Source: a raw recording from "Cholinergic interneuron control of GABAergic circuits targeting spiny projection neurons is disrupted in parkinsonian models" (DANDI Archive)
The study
The authors ask how striatal cholinergic interneurons, which release acetylcholine, act on GABAergic circuits that target spiny projection neurons, comparing healthy mice with mouse models of Parkinson's disease.

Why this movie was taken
It is one of many repeated trials, collected to measure electrically evoked acetylcholine release in slices from control and model mice. This is a control C57BL/6 male (mouse 2, slice 1, field 2, trial 2). A 280 µm sagittal brain slice was imaged by two-photon microscopy at 920 nm. GRAB-ACh3.0 is a membrane sensor that brightens when it binds extracellular acetylcholine. Left: fluorescence, fixed contrast. Right: dF/F against the 3 s before the pulse, black -20% to white +150%. The field is a disc 50 µm across; corners and central dot are unscanned. The clip runs 0 to 8.682 s in 170 frames, about 51 ms apart. One electrical pulse is logged at 4.95 s, from a bipolar electrode outside the field. No drug is named in the caption. Frames are averaged over three in time and smoothed in space, so onset is slightly blurred; flicker is photon noise. Motion and bleaching are uncorrected; the picture may be rotated or mirrored.

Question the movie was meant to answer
Does the acetylcholine signal change after a single electrical pulse and, if so, when, where, how strongly and for how long?

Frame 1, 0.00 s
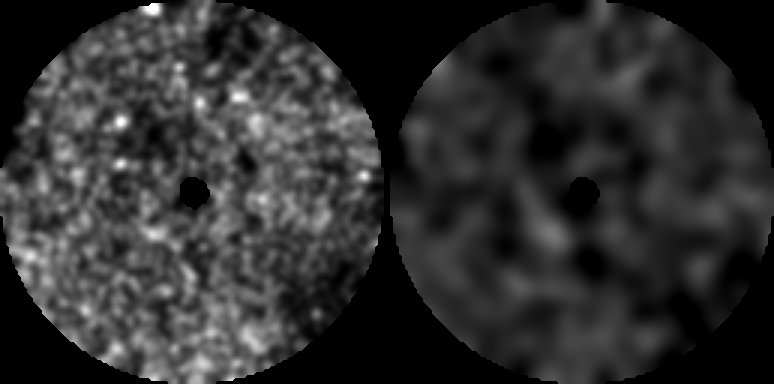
The striatal neuropil here is at rest, nearly five seconds before the pulse. The sensor's fluorescence fills the disc as a fine grain with no organised hot spot. dF/F averages about +7%, so the whole field starts slightly brighter than its later pre-pulse reference; one frame cannot say whether that is cholinergic tone or sensor that has not yet bleached. The soft light and dark patches on top are what photon noise would give after smoothing, so I would not read them as local release.

The acetylcholine comes mainly from cholinergic interneurons. Known from other work, they are a small fraction of striatal neurons, yet their axons arborise so extensively (PMC8878708) that a field 50 µm across should hold many release sites. They often fire spontaneously in slices, and acetylcholinesterase quickly breaks down what they release, so the baseline may include a low cholinergic tone that dF/F normalises away. GRAB-ACh3.0, built on a muscarinic receptor, sits in cell membranes and reports transmitter reaching the extracellular space. The few larger dim areas, such as the one near the lower edge, are probably cell bodies or fibre bundles with little labelled membrane.

The pulse should depolarise cholinergic axons directly, letting calcium in and triggering vesicle fusion. The rise will then reflect release, and the fall will combine diffusion, enzymatic breakdown and the sensor's own unbinding. This control slice sets the reference for the parkinsonian mice.

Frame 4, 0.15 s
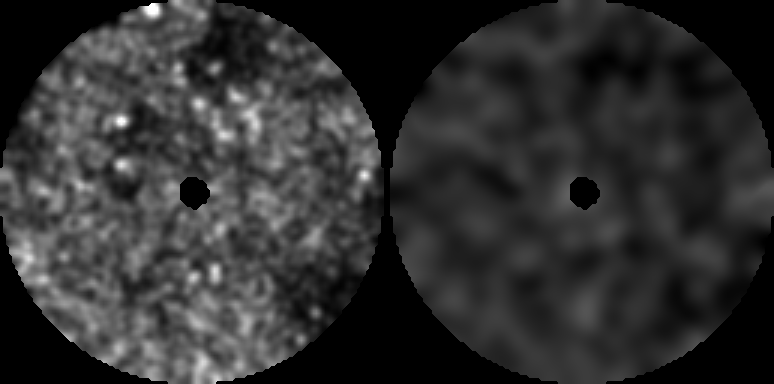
The striatal neuropil stays at rest: over 0.15 s, extracellular acetylcholine shows no detectable net change. Faint dF/F patches come and go between neighbouring frames without growing or spreading from a source, and the strongest ones at the start fade within a frame or two. This fits photon noise better than spontaneous release; the first frame is probably grainier because it has fewer neighbours to average with. Steady tonic release would also go unseen, because it is part of the baseline.

I would refine the first note: a few small bright puncta do persist in the fluorescence. They have no matching rise in dF/F, so they are fixed structures, probably sensor-rich membrane or autofluorescent granules, rather than active release sites. The larger dim areas near the edge of the field also hold their places, which supports reading them as somata or fibre bundles with little labelled membrane.

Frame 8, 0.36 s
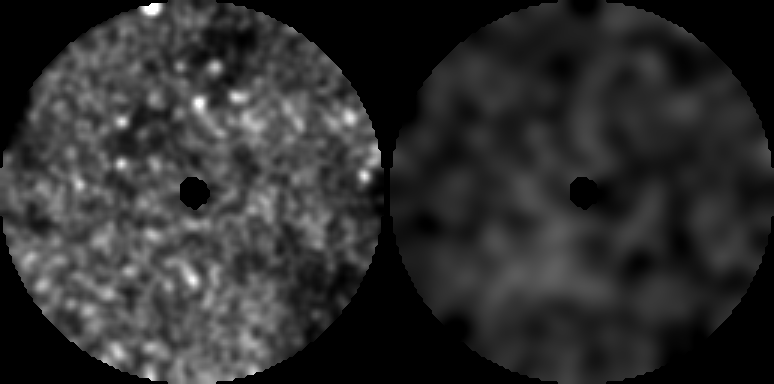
The striatal neuropil is still at rest, with no field-wide rise in extracellular acetylcholine. The one candidate for local release is a faint, broad dF/F patch just off the centre of the field, visible at 0.31 s and slightly stronger at 0.36 s. A spontaneously firing cholinergic axon could produce something like this, since release from its varicosities would spread over several micrometres. However, the patch is barely above the flicker elsewhere, and neighbouring frames share raw data through the averaging, so lasting two frames is weak evidence. I would leave it as probable noise unless it grows or recurs in the same place.

The bright puncta keep their positions but not their brightness: the pair beside a dim area weakens while one nearer the top of the field strengthens. Stable positions still favour fixed structures. Their uneven brightness is probably photon noise or a slight focus shift, as no matching acetylcholine signal appears around them.

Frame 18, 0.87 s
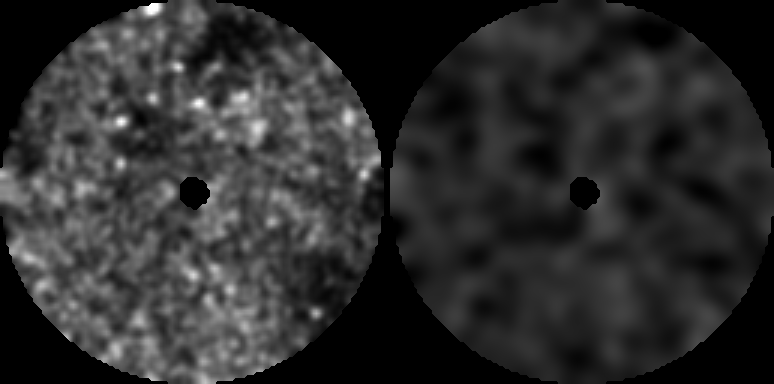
The striatal neuropil remains at rest, with no local rise in extracellular acetylcholine that lasts. The whole field does dim slightly and evenly: dF/F slips from about 6% at 0.36 s to about 4% at 0.87 s. Early bleaching of the sensor once the laser is scanning is the likeliest cause, because the same early sag appears in other recordings of this series; a fall in cholinergic tone would look alike in this field alone.

The broad patch I held open at 0.36 s has broken into weak fragments by 0.46 s, and nothing comparable stays in its place afterward. Another faint patch beside the centre at 0.77 s has largely gone by 0.87 s. A single noisy raw frame is spread over three frames here, which is enough to make such brief, isolated flickers, so photon noise is the better reading for both.

The cholinergic interneurons may still be firing spontaneously. Single release events, quickly cleared by acetylcholinesterase, could fall below this noise, and steady tone is hidden in the baseline. The puncta and dim areas hold their places, so there is no obvious tissue drift that could mimic a transmitter signal.

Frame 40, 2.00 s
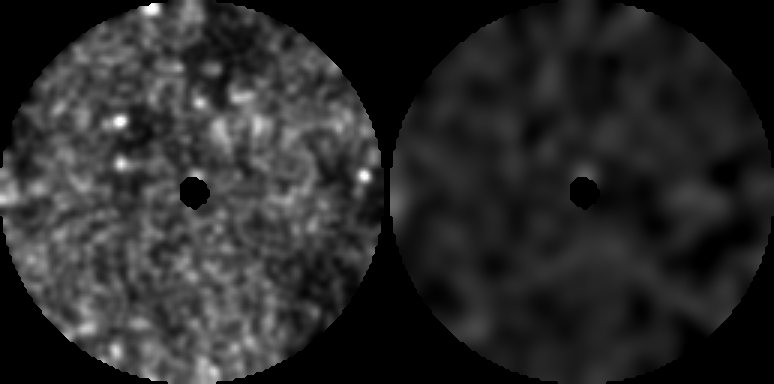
The striatal neuropil is still at rest, and extracellular acetylcholine shows no sustained local rise over this second. The most compact dF/F spot, at 1.08 s, is gone by 1.23 s. It lies over the dim area near the edge of the field, where little sensor fluorescence makes the ratio especially noisy, so it is a weak candidate for release. A broader patch between the centre and the edge appears at 1.23 s and again nearby at 2.00 s, but it is absent at 1.64 s and stays within the flicker. I would not call it a recurring release site.

The field's dF/F continues to sink, from about 4% at 0.87 s to near zero at 2.00 s. The fall is smooth and shared by the whole field, and other control fields and a parkinsonian-model field sag in the same way over the same seconds. Sensor bleaching is therefore the simplest explanation, though a small fall in cholinergic tone cannot be excluded from this recording. Puncta and dim areas keep their places, so the tissue remains steady enough for the coming pulse to be compared with this baseline.

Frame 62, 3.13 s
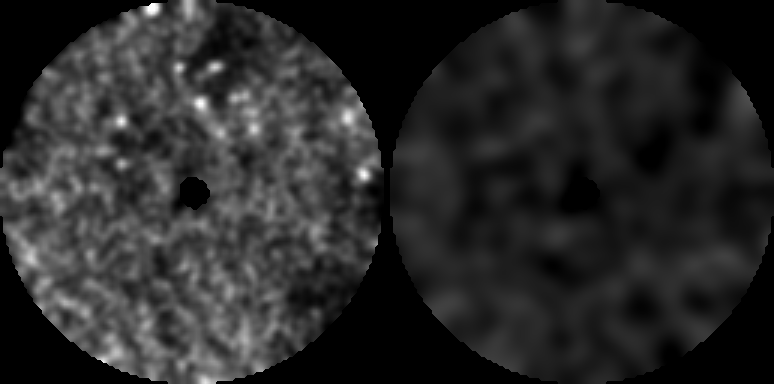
Extracellular acetylcholine in the striatal neuropil still shows no sustained rise, local or field-wide. The best candidate lies over the dim area near the top of the field: dF/F rises faintly there at 2.57 s, has faded by 2.77 s, reaches its strongest at 2.93 s and is gone by 3.13 s. Cholinergic varicosities firing repeatedly could do this. However, sparse sensor makes the ratio noisy there, and a bright punctum beside it stays visible at 3.13 s without a matching dF/F signal, so noise is more likely.

The early fall in dF/F has nearly levelled off: the field mean loses only about half a point over this second, after losing about six in the first two. A decay that starts steeply and flattens fits bleaching of the more exposed sensor better than an interneuron network changing its firing. From about 1.95 s the tissue is also supplying its own dF/F reference, so values near zero mean a steady level, not absent acetylcholine. Dim areas and puncta hold their places.

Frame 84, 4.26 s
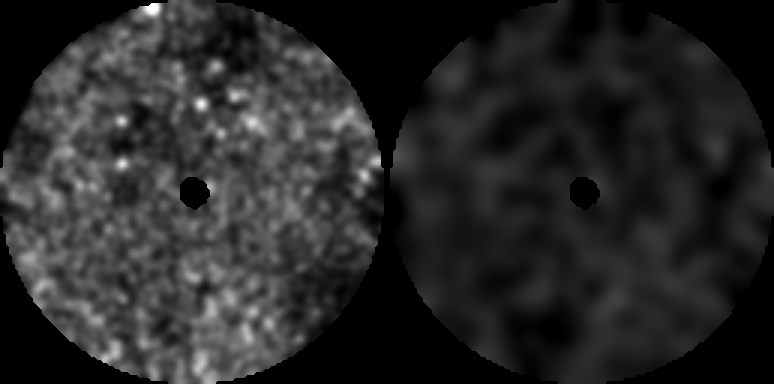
Extracellular acetylcholine in the striatal neuropil is still holding steady, with no sustained rise before the pulse. The best candidate for local release is a small dF/F spot near the edge of the field at 3.34 s. It is almost gone by 3.49 s, and a faint streak close by at 4.06 s has disappeared by 4.26 s, so neither outlasts the flicker.

In other slice work, cholinergic interneurons often pace at about one to several spikes per second, so axons crossing this field could have fired several times by now. If they did, their unsynchronised release was probably too small or too quickly hydrolysed to stand out; silent or severed axons would look the same. A pulse that recruits many axons together should be far easier to detect.

The puncta keep their places, but one near the edge dims by 4.26 s while another brightens, probably through noise or slight focus drift.

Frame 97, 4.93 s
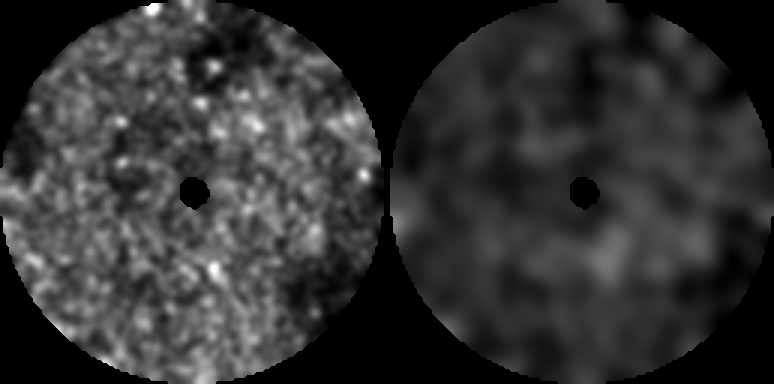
Acetylcholine release has probably just begun. After staying within the flicker through 4.83 s, dF/F is raised across most of the field at 4.93 s, with the strongest broad patch just below the centre. This frame is labelled just before the 4.95 s pulse, but its three-frame average takes in the next frame, so it probably carries a diluted start of the response rather than release ahead of the pulse.

A rise this broad within about a frame suggests that many cholinergic varicosities released together. Transmitter spreading from a single site should instead make a local spot that widens. Direct depolarisation of axons fits this speed, though fast synaptic recruitment of the interneurons cannot be excluded. The patchiness could reflect uneven release sites or sensor, but noise still contributes. A brief stimulus artefact would vanish in the next frames, whereas bound sensor should keep brightening or stay bright. The puncta hold their places, so gross tissue movement is an unlikely cause.

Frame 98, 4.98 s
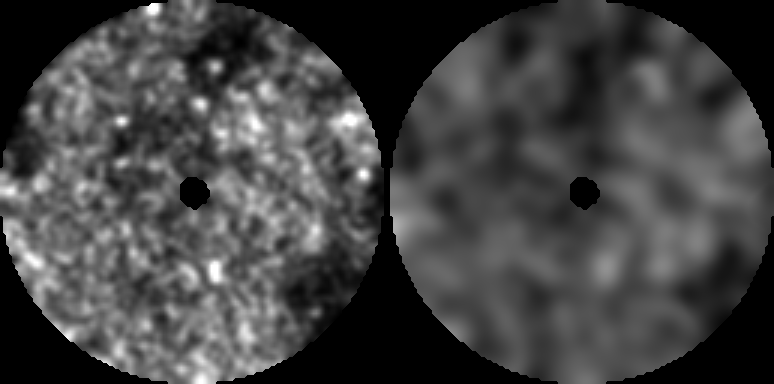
Cholinergic axons across the field have now released acetylcholine, and more of the sensor is bound. Mean dF/F climbs from about 11% at 4.93 s to 29% at 4.98 s, and nine tenths of the patches of neuropil large enough to measure clear their own noise. This supports the onset reading at 4.93 s.

The averaging gives the middle frame half the weight and each neighbour a quarter, so a sudden jump would put about a quarter of itself into the earlier frame and three quarters into this one. The observed steps are close to that, so the true rise probably takes no more than about one 51 ms frame. All sectors of the field rise together and no front crosses it, which fits near-synchronous release from many varicosities, with diffusion blending their outputs.

Release or its detection is uneven. A punctum below the centre, already brighter at 4.93 s, now exceeds anything it did at rest, at least 1.8 times its resting level where the display saturates, and the dF/F around it is about 70%. It could be sensor-rich membrane beside active varicosities. The dim areas near the top and the lower edge respond weakly, at under 10%. A ratio should correct for sparse sensor, so their light is probably mostly unresponsive background, as expected over somata or fibre bundles. Puncta hold their places, so movement does not explain the rise.

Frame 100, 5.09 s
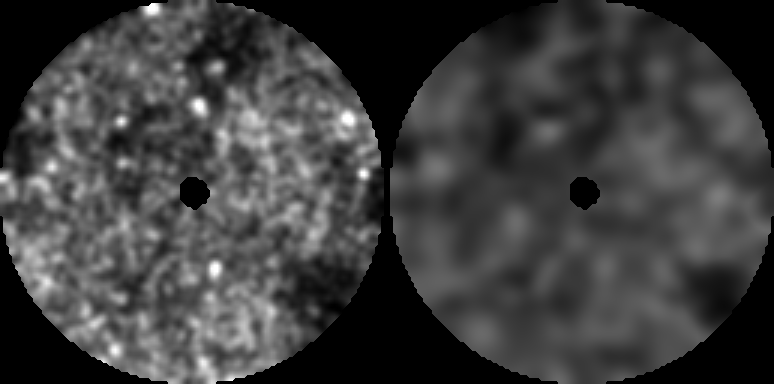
Extracellular acetylcholine has passed its early peak and the signal is falling. Mean dF/F edges up from 29% at 4.98 s to 32% at 5.03 s, when a band between the centre and the edge is strongest, then drops to about 24% at 5.09 s. Regions fade in place without spreading outward. That fits a brief, near-synchronous release now being cleared by acetylcholinesterase and diffusion, with no sign of continued release keeping the level up. A quarter of the signal is lost in about 50 ms, so the sensor here must be letting go of its transmitter quickly; averaging also blunts the crest, so the true peak was probably higher.

A stimulus artefact confined to one raw frame would already be gone, because averaging carries it into only three frames, of which 5.03 s would be the last. The strong signal left at 5.09 s is therefore good evidence for bound sensor.

The punctum below the centre stays bright through these frames. The dim areas near the top and the lower edge still respond weakly, supporting sparse responsive membrane there.

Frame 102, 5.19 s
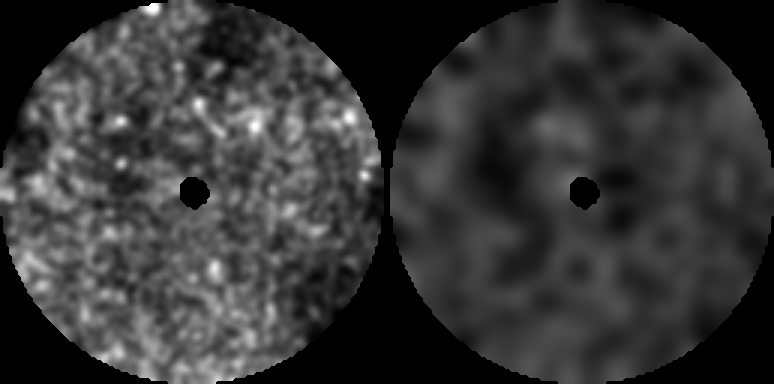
Acetylcholine is being cleared across the whole field, and no second wave of release has appeared. Mean dF/F falls through 18% at 5.14 s to 14% at 5.19 s, a little under half its peak and about 0.25 s after the pulse. Regions dim in place with no spreading front, as expected if acetylcholinesterase works locally around many release sites. In other striatal slices a drug that inhibits the enzyme prolongs this same sensor's single-pulse signal without changing its peak (PMC13449880), so hydrolysis probably sets much of this pace, although sensor unbinding may add to it.

Two local signals stand out from the general fall. The punctum below the centre keeps a raised signal, with dF/F around it still about 30%, so it fades along with the field from a higher start. A patch above the centre behaves differently: it was weaker than the field at the peak, brightens to about 50% by 5.14 s while everything else falls, and only then begins to fade. Late local release could do that, but it lies over dimmer tissue where the ratio is noisy, and flickers almost as strong occur at rest, so I would not rely on it.

The dim area near the lower edge nearly matches its surroundings at 5.19 s, but its ratio swings by about 9 points from frame to frame. Averaged since the peak it has responded well under half as strongly as the brighter neuropil, so sparse responsive membrane remains the better reading.

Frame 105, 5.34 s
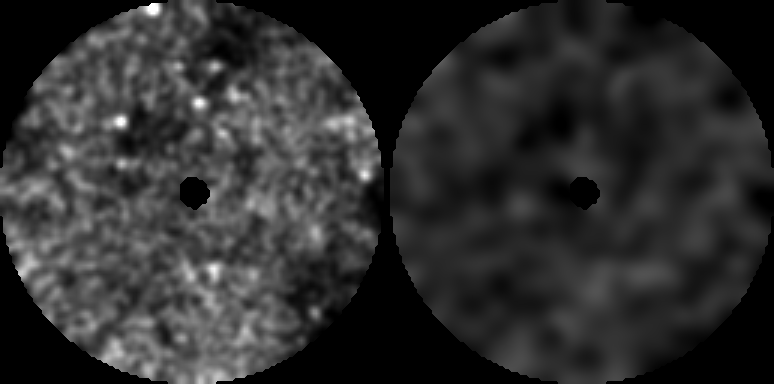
Acetylcholine's signal is nearing rest, about 0.4 s after the pulse. Mean dF/F drops from 14% to 8% by 5.29 s and 6% at 5.34 s, still about 7 points above the level just before the pulse. The fall since the peak follows a single exponential with a time constant near 0.2 s, so the signal loses about half its height every 0.14 s. No renewed rise interrupts this, so the cholinergic axons probably released one brief volley. Sensor unbinding can be no slower than the signal itself, so it cannot hide a much longer acetylcholine transient here; free transmitter may well have been removed earlier.

The patch above the centre has gone by 5.29 s and its place is darker than the field at 5.34 s, which makes lasting release there unlikely. The punctum below the centre is still brighter than at rest, though it is fading. A new spot beside the centre appears only at 5.34 s and is within the flicker. The tissue shows no measurable drift or loss of sharpness, so the local changes are better put down to photon noise than to focus.

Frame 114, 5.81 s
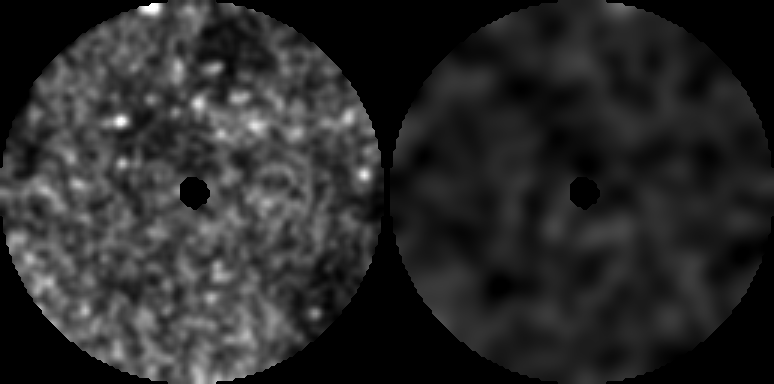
Acetylcholine's evoked signal has settled close to rest. Mean dF/F falls from 6% at 5.34 s to about 1% at 5.45 s, half a second after the pulse, and stays near 1-2% until it reaches 0.5% at 5.81 s. That last remnant is about one point above the level just before the pulse, no more than the usual wobble of the field, so any tail of slowly unbinding sensor is within the noise. The axons show no second volley.

The longest-lasting candidate for late local release, a faint patch between the centre and the upper edge, appears around 5.45 s, is strongest near 5.50 s, is still there at 5.70 s and has gone by 5.75 s. That is longer than averaging alone explains, but patches as strong and as long turn up before the pulse, so noise remains the simpler reading.

In other work, cholinergic interneurons can pause after strong activation (PMC12187130), and M2/M4 autoreceptors restrain their release (PMC6587740). A lost tone might pull dF/F below baseline, but no clear undershoot appears; tone may be too low to detect.

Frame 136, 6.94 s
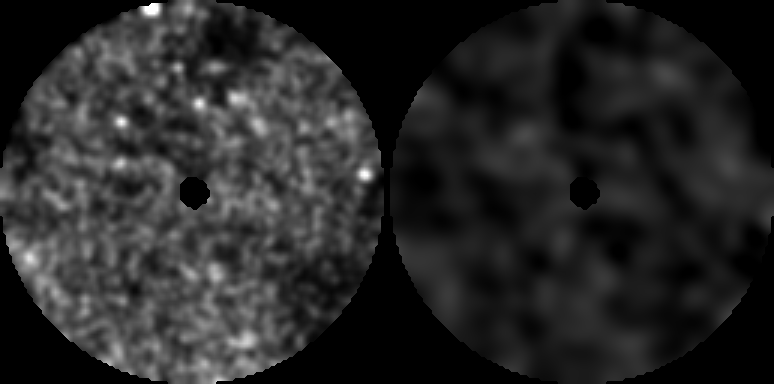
Extracellular acetylcholine shows neither a delayed second release nor a clear dip through 6.94 s, two seconds after the pulse. The compact spots near the edge at 6.01 and 6.58 s, and a broader patch at 6.73 s, appear in different places and do not persist, so they look like noise rather than a reactivated release site.

In other slice work, dopamine acting on D2 receptors promotes the cholinergic interneurons' pause (PMC12187130), and stimulating dopamine terminals gives a drop in their firing followed by delayed excitation at 0.4-0.6 s (PMC6587740). A rebound on that schedule would fall before this interval, and none stood out then either; weak or unsynchronised changes in firing could be hidden by the noise. The quiet does argue against the pulse having started sustained, synchronous firing.

Mean dF/F slips from about 0.5% at 5.81 s to about -2.4% at 6.94 s. Part of this is the last remnant of the response; the rest lies close to the slow decline already under way before the pulse, and other fields show a similar slow sag, so bleaching explains it without a loss of cholinergic tone. The puncta and dim areas keep their places.

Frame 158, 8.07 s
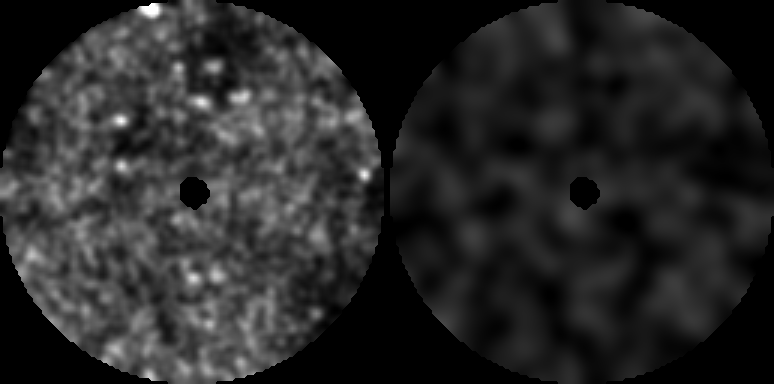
Extracellular acetylcholine stays at rest through 8.07 s, just over three seconds after the pulse, so the evoked release still stands as one brief event. Mean dF/F wanders between about -3 and -0.5%, with no rebound and no dip beyond the field's slow decline. The cholinergic axons may have resumed unsynchronised firing, but this trial cannot tell that from silence.

The best candidate for local release is a faint patch near the top of the field, present at 7.86 s and again in about the same place at 8.07 s. These frames are too far apart to share averaged data, so the recurrence is slightly more interesting than earlier flickers. It is still no brighter than patches that vanish elsewhere, such as an arc near the lower edge at 7.71 s, so noise remains likelier.

The level sits one to two points below that just before the pulse, where slow bleaching would have carried it, so a lost tone is not needed to explain it. Two puncta below the centre brighten at 8.07 s without a distinct dF/F rise; the change is within the frame-to-frame noise of such spots.

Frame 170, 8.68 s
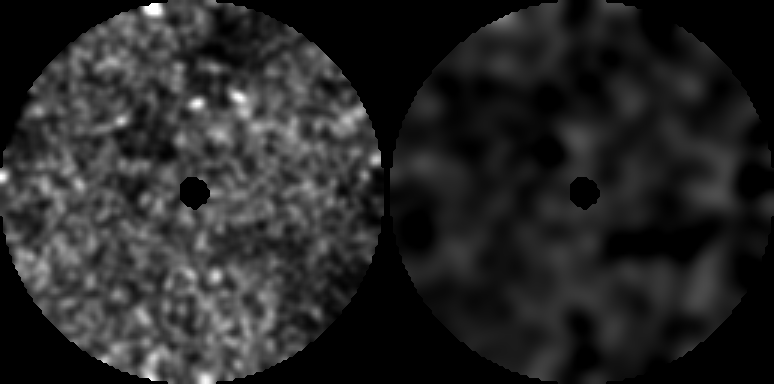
Extracellular acetylcholine shows no late release to the end of the recording, 3.7 s after the pulse. Mean dF/F ends near -3%, about two points below its level just before the pulse; the slow decline running since the first frame, present in other fields too, accounts for this without a fall in tone. The most repeated candidate, a faint dF/F spot beside the centre at 8.07-8.27 s, weakens, returns and has faded again by 8.43 s, with no lasting growth. The stronger patches at 8.68 s come with equally strong dark ones; this last frame probably has fewer neighbours to average, so noise explains both better than renewed firing. The patch near the top that I noted at 8.07 s does not persist as a release site.

Across the trial, one pulse evoked a single field-wide release within about a frame. Mean dF/F peaked at 32%, blunted by averaging, fell to half within about 0.2 s of the pulse and was near baseline by 0.5 s. Many cholinergic varicosities probably released together, with acetylcholinesterase, diffusion and sensor unbinding shaping the fall. One punctum below the centre responded more strongly than its surroundings. Whether it is a lasting hotspot, which axons were recruited, and how parkinsonian mice differ need repeated trials and drug controls.

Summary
Cholinergic interneurons supply this striatal neuropil with acetylcholine through densely branched axons, and GRAB-ACh3.0 reports what reaches the extracellular space. From 0 to 4.88 s, the sensor shows only flicker and no release site that persists, on top of a slow field-wide decline: mean dF/F goes from about +7% at the start to about -1% just before the pulse and -3% at the end. Five other recordings from the series decline in the same way, so bleaching is the likeliest cause. A steady cholinergic tone could still be hidden in the baseline. At 4.93-4.98 s, acetylcholine rises across most of the field within about a frame, with no travelling front. Near-synchronous release from many varicosities is the likeliest cause, through direct axon depolarisation or fast recruitment of the interneurons. Mean dF/F peaks at 32% at 5.03 s, is a little under half that at 5.19 s, 6% at 5.34 s and about 1% by 5.45 s. The fall has a time constant near 0.2 s. Acetylcholinesterase, diffusion and sensor unbinding probably share it. No second wave, rebound or clear dip beyond the slow decline follows up to 8.68 s.

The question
Yes: the acetylcholine signal rises after one pulse. The movie answers when, how strongly and how long clearly, but where only partly. The rise begins at the logged 4.95 s pulse, within one 51 ms frame; its trace at 4.93 s is probably frame averaging. It covers most of the neuropil at 4.98-5.03 s, unevenly, and is weak (under 10%) over the two large dim areas. Mean dF/F reaches 32%, 33 points above the level just before the pulse; allowing for the averaging, the true peak may be nearer 44%. It halves within about 0.2 s of the pulse and is near baseline by 0.5 s. This is a small response for a control: four other control fields peaked at about 49-72%. Frames at 2.00, 4.98, 5.34 and 8.68 s show rest, response, late decay and continued quiet. One trial cannot establish lasting hotspots, or show how far release extends beyond the field.

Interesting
1. A punctum below the centre brightens to about 1.8 times its resting level from 4.93 to 5.14 s, with about 70% dF/F around it, and fades by about 5.45 s. Averaged over 4.98-5.19 s, its excess over the field-wide rise is well above any found in matched rest windows. It could be sensor-rich membrane beside active varicosities. I am fairly confident of the strong local response, but not that it marks a fixed release site. Aligning repeated trials and labelling cholinergic axons would test it.

2. The evoked signal falls quickly and in place. Efficient local hydrolysis could confine acetylcholine to a brief pulse; in other slices an acetylcholinesterase-inhibiting drug prolongs this sensor's signal (PMC13449880). Three other control fields decay about as fast, but one, from another mouse, takes about 0.7 s. If the sensor itself behaves alike in all of them, that slow field points to slower clearance or longer release. I am confident of the fast fall here, only moderately of the cause. An acetylcholinesterase inhibitor in this slice and calibrated acetylcholine puffs would help separate enzyme from sensor.

3. No clear dip or rebound follows release. Tone may be too low to see, or the interneurons may not have paused together. Confidence is low, as noise and bleaching could hide either. Averaged trials, a muscarinic antagonist to reveal the sensor's tonic signal, and simultaneous interneuron recordings would help.

